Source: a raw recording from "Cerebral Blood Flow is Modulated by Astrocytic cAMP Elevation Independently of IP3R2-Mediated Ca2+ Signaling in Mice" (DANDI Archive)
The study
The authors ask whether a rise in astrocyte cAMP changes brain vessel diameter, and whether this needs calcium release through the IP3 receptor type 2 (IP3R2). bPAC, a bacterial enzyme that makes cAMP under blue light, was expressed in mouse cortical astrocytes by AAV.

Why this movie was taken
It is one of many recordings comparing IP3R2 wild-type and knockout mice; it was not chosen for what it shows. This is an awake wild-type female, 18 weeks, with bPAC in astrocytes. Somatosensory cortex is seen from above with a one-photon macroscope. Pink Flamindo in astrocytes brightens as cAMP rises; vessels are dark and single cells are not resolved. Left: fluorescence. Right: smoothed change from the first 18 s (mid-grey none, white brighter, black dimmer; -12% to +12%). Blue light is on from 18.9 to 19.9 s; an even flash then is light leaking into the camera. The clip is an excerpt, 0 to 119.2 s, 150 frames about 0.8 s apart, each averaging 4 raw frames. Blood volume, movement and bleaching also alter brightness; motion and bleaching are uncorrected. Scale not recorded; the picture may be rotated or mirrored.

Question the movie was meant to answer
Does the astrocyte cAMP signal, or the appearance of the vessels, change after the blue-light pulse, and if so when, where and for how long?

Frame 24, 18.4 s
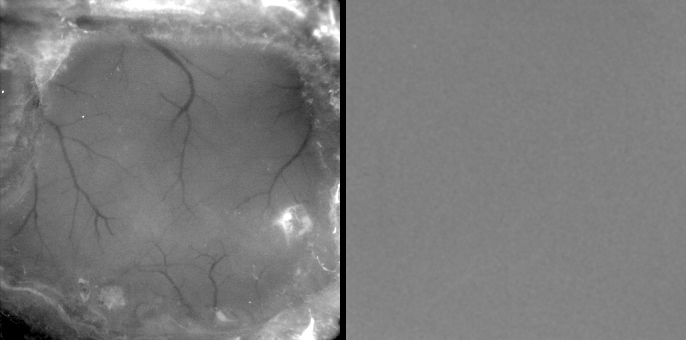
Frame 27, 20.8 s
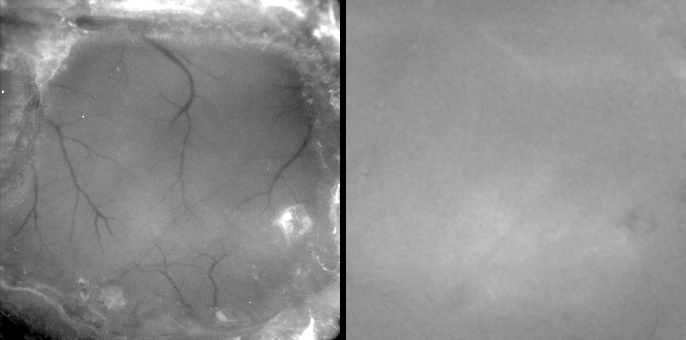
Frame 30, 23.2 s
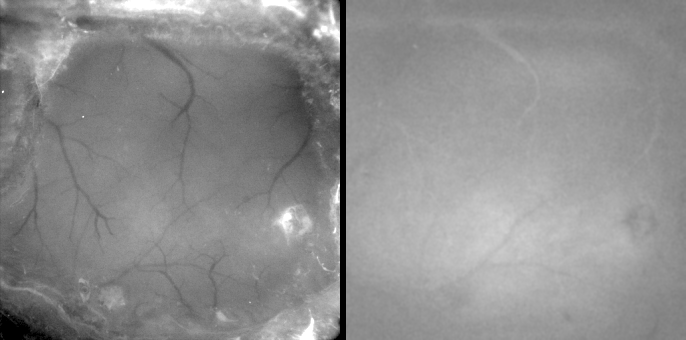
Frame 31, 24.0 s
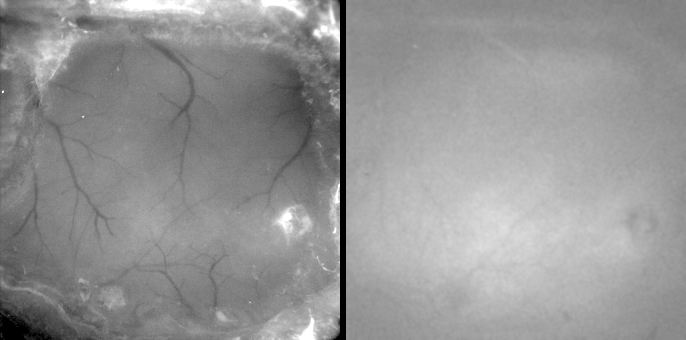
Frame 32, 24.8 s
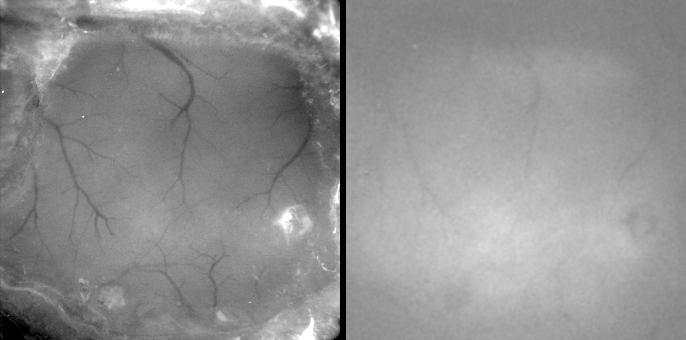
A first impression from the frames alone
The post-flash vessel response and the spontaneous 63-68 s event may be one stereotyped sequence. Seen in frames: at 20.0-20.8 s the upper central trunk brightens, as does the nearby border, though leaked light contributes at 20.0 s. The notes then record a brief overall dip at 21.6 s, the presumed artery darkening with trunks brightening at 22.4-23.2 s, and recovery by 24.8 s. At 64.0 s the same upper trunk and the border near it brighten with no pulse, the cortex dims at 64.8 s, and the notes record the arterial darkening at 65.6 s and recovery by 68.0 s. The notes compare only the artery-vein step. The order of precursor, dip, paired change and recovery also looks shared. Inference: the flash may have triggered a startle or movement programme the mouse also runs spontaneously, so this response need not be a cAMP effect. A difference left after aligning the two events would be the better candidate for a cAMP-specific part.

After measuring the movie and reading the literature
Post-light vessel change resembles the mouse's spontaneous vessel events
In the seconds after one blue-light pulse, the veins on a mouse's brain looked brighter and an artery darker, but the same pattern appeared five more times without the light in two recordings of that mouse, once before any light, so the brief vessel change need not come from the astrocyte signal that the light switched on.

What is missing comes first: no movement or pupil record, no light-matched mouse without bPAC and no unaveraged frames. The cause of the event is therefore untested.

About three seconds after the light went off, the large surface veins of this mouse looked brighter and a lower branching vessel, presumably an artery, looked darker. The first reader saw something similar at 63-68 s, without light, and proposed one programme. The two maps correlate at 0.67, or 0.59 with the general vessel pattern removed; none of 198 other windows matches either value. Leaked light predicts far too little contrast to explain the early brightening of the trunk.

Five light-free events pass the threshold in two recordings of this mouse. Tissue brightens before 5 of 5 and dims around 4 of 5; the bump-then-dip order is met in 4 of 5, against 9-11% of all windows. One event, in recording 318, comes six seconds before the light. There the flash raised tissue brightness by 3-5% but evoked no such event. So the pattern needs no light, and light with the tissue rise is not sufficient, though a refractory period after that event is possible.

A strictly stereotyped sequence is not supported. After the flash the precursor merges into the main change; at 64 s the trunk nearly returns to baseline in between. The precursor maps agree poorly (0.26), border brightening is weak at that stage, and the post-flash event is 1.2 to 2.4 times larger.

A movement or arousal event is my inference. The image shifts slightly at 63.2 s, and vein brightening correlates with small motion in 5 of 6 recordings. The exception, 318, is the same mouse, and 2 of 5 events follow ordinary motion. Across other movies, prompt flash-locked vein brightening occurs in 2 of 5, one a knockout in which thin vessels then darken. Coincidence is not excluded: 8-12% of four-second windows hold an event.

The nearest paper opened is PMC10487464, where a blue LED dilated arterioles in awake mice without the opsin and startle was suggested. Early emptying of sinus-draining veins at locomotion onset is described in PMC11931294. What is new is only the match of one post-flash event to the same mouse's spontaneous events. The source paper could not be opened; its record lists startle as a comparison.

The tissue brightening lasting to about 45 s is separate and is not explained by this. The modest consequence: in this trial, the first five seconds after the flash cannot be read as a cAMP effect. Sensor-only mice given the same light, with movement recorded, would settle it.

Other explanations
1. Coincidence: 8-12% of flash-free 4 s windows in these two recordings hold such an event. E1 is the largest (index 8.6, others at most 5.8), and vein brightening is prompt in 2 other movies, which favours triggering. About 20%.
2. cAMP-driven dilation with passive venous change. For: larger E1; timing. Against: over by 24.8 s while the signal stays high to about 45 s; same map without light; absent in 318. Sole cause about 10%; contributing to the extra amplitude about 20%.
3. Direct photodilation by blue light (PMC5290324, abstract only). Could add to E1; cannot explain the 5 light-free events. About 7% as main cause.
4. Light leak: predicted trunk contrast too small, vessels peak 2.5-3.3 s after light-off. About 2%.
5. Movement or focus artefact: lateral shift does not resemble the maps (|r| up to 0.08); focus change is not fully excluded, but veins and artery change in opposite directions. About 8%.
6. Refractoriness: the 318 event at 12.8 s may have suppressed a flash-triggered one. Not excluded; it weakens 318 as a negative.

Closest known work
Nearest opened: PMC10487464 (passages read). Cortical vessels seen through thinned skull in awake mice, blue LED: control mice without the opsin also showed arteriole dilation (17.9% against 14.5%), and the authors suggest the mouse sees the light and is startled. Same: the flash-as-startle idea. New here: a post-flash event matched to individual spontaneous events of the same mouse, including veins.
PMC11931294 (Eyre 2025; passages read): at locomotion onset, draining veins from the sagittal sinus lose haemoglobin early, before arteries gain it. Same: large trunk near a sinus-like edge brightens early, artery darkens. Differs: locomotion recorded, four wavelengths, no light pulse.
PMC6981284 (passages read): a startling air puff rarely raised astrocyte cAMP, so startle need not produce the sustained rise.
PMC5290324 (abstract, a check, not opened): blue light alone dilates arterioles in naive mice.
PMC8802326 (abstract, a check, not opened): fidgeting drives spontaneous haemodynamic signals.

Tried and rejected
Leak as cause of the trunk precursor: rejected. Lateral movement as source of the maps: rejected. A generic dark-vessel index hid even the visible main-movie event because it mixes arteries and veins, so its nulls were not used; the motion coupling in a check rests on that index and is weaker evidence for it. A check crashed on the second movie; a check replaced it. Saturated spots in other mice's change panels were masked. Pattern correlations in other mice use generic vessel maps and are not proof of the same sequence. The a check event average had only 3 events; a check gives the per-event count instead. Subtraction for a cAMP-specific part: no different map resolved, only larger amplitude. Processing: the change panel divides by the first 18 s, so added light can make dark vessels look brighter, but this was measured for leak and is absent after f27; the 4-frame averaging cannot make events but limits lags to 0.8 s steps; smoothing and the excerpt do not create opposite changes in veins and artery.

